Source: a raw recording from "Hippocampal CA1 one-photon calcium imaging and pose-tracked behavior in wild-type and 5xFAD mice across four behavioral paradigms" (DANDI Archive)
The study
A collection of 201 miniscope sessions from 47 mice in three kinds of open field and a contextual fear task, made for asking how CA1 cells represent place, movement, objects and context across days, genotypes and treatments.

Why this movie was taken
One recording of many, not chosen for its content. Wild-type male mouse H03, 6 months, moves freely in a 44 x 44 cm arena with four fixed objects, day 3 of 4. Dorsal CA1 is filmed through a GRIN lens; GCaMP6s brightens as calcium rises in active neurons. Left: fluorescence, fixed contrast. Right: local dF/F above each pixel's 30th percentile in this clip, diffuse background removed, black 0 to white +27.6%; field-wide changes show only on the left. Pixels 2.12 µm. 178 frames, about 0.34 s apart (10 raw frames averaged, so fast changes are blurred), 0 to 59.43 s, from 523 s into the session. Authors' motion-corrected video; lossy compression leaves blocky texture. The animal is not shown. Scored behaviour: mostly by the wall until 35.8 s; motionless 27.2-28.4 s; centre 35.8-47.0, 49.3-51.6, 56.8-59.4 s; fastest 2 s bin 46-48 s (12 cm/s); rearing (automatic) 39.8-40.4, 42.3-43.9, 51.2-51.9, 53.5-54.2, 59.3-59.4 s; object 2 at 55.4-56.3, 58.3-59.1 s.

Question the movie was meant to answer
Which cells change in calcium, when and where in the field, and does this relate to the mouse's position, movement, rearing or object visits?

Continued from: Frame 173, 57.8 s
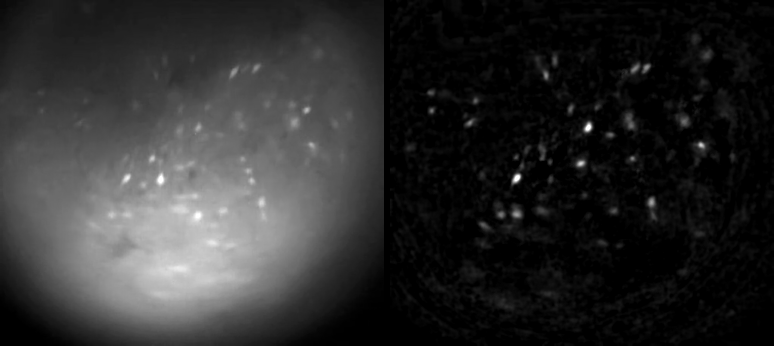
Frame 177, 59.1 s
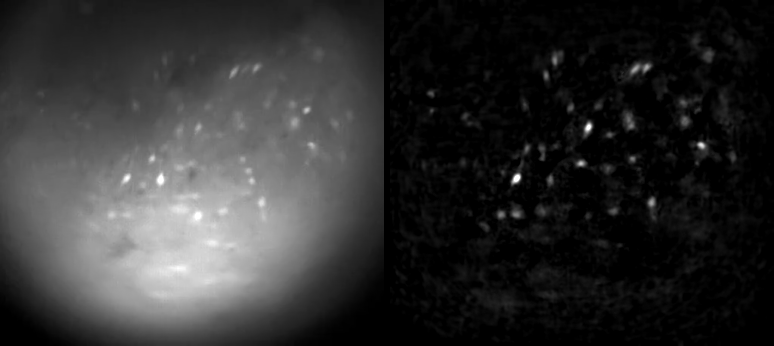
The second object 2 visit (58.3-59.1 s) brings one upper-end neuron back to its first-visit level, without recruiting a new ensemble. The neuron that lit during the first visit has lost about 40% of that signal by 58.1-58.4 s, then rises from 58.8 s to within about a tenth of its earlier peak. A second bout of firing near the object would fit. Against that, the step starts from residual calcium, its active neighbour gains a little at the same time, and a weak rise from the same spot at 31.9-32.2 s came with the mouse by the wall and in a corner, so place, heading or a slight focal shift remain possible. Two visits are suggestive, not a test passed.

In the pair outside the band, the upper cell brightens as the lower dims, so they are separate neurons under different drive. Scattered cells beyond the band and the two lower-end neighbours lose signal, as expected after brief firing.

Two strong band somata stay bright through contact, so object 2 is unlikely to drive them specifically. A thin strand from the lower one becomes clearer by 58.4 s and persists, probably a calcium-filled dendrite.

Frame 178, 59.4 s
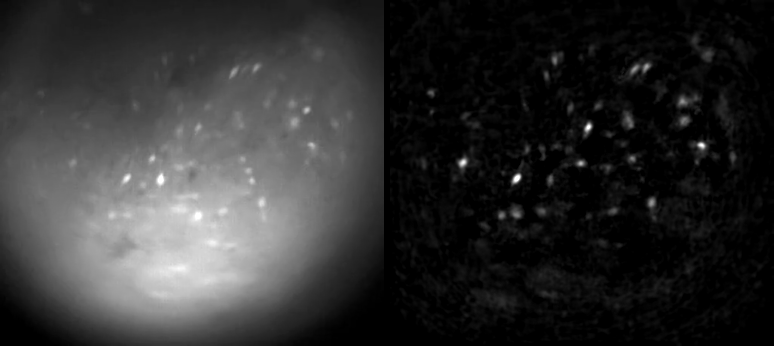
A single CA1 neuron outside the band, beyond the lower strong soma, fires abruptly as the clip ends. It has almost no signal at 59.1 s, but is a bright compact soma at 59.4 s in both dF/F and raw fluorescence. A burst can load GCaMP6s this quickly, and since its neighbours do not brighten with it, a focal shift is unlikely. The rise coincides with the scored rear (from 59.3 s), just after object 2 contact ends, but averaging hides which came first. Rearing, leaving the object and place in the centre all remain possible.

The two strong band somata keep their calcium, while the strand from the lower one and the dim cell at its far end weaken. A thin dendrite clearing calcium faster than its soma would fit.

Across the clip, individual neurons turn over while a few stay active. No cell has responded consistently to rears. One upper-end neuron gained at both object 2 visits, but not there alone, and place coding remains untested without a position trace.

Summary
CA1 pyramidal neurons fire sparsely, and GCaMP6s turns each burst into a calcium signal that outlasts the spikes. Over the minute, active cells turn over while a few stay calcium-loaded. A central group active at 0 s runs down within seconds, then fires with neighbours and haze near 6.7 and 12 s; its members later fire at different times, so it is several neurons in a row. One compact cell bursts at about 10, 12.8 and 16 s and then clears, halving in under four seconds. Most of the band quiets around the stop (27.2-28.4 s), although one lower-end neuron fires just before it. From 31 to 34 s several groups overlap as the mouse speeds up, and the ensemble turns over at 34.9 s, before the centre crossing (35.8 s). Part of the central chain fires in step at 41.3 s and again at 45 s, then neighbours join during fast running. Later, two strong band somata persist through zone changes, rears and object visits while other cells switch on and off. The diffuse fluorescence of the whole field rises and falls with running speed throughout.

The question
Partly. The movie shows which cells change and when: compare 0.0, 16.8, 37.6, 49.7 and 59.4 s. The clearest behavioural relation is with movement. Field-wide fluorescence follows the mouse's speed in two-second bins (rank correlation 0.78, higher than at any time-shifted alignment), is lowest while the mouse is still (5.7 and 27.9 s) and peaks at 48.7 s just after the fastest run. Five other clips from the collection show the same sign (0.44-0.62). Active sources also rise from roughly 5-12 to 17-28 per frame after 34 s, but mostly as one slow step. Diffuse one-photon light mixes out-of-focus cells, neuropil, blood flow and focus (PMC5871355), so this is not yet a neuronal speed code. At single-cell level no source followed the rears consistently: the neuron bright at the first rear gained only slightly, just before the second. One upper-end neuron lit during object 2 contact (56.1 s) and returned to nearly that level at the second visit, but the same spot had brightened weakly near 32 s by the wall. The lone cell firing at 59.4 s matches the position active at 49.7 s, when no rear was scored. Without a position trace, place coding remains untested.

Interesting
1. One strong band soma is bright at 37.6, 49.7 and 59.4 s but not at 0.0 or 16.8 s. It ramps up over several seconds from 35 s and outlasts every zone change. The neuron may enter a sustained, excitable state; a broad place field or focal drift is possible. I am moderately sure of the persistence, unsure of the cause. Test: extract its trace across the session and compare it with position, speed and focus.

2. Smooth sources about 40-60 µm wide appear near the far edge (22-32 s) and below the band (from 19 s), against 14-26 µm for sharp somata. The strongest rises in about a second and halves in four, barely slower than nearby neurons (2-3.7 s). Out-of-focus neurons are therefore at least as likely as astrocytes; confidence is low. Test: two-photon imaging with an astrocyte marker.

3. Central cells twice brighten with neighbours and haze (6.7 and 11.8 s), and the second time the haze begins about a second before the somata. Shared input may recruit many cells weakly and a few strongly. Confidence is low, since focal shifts may contribute. Test: unaveraged frames with motion traces and simultaneous field-potential recording.

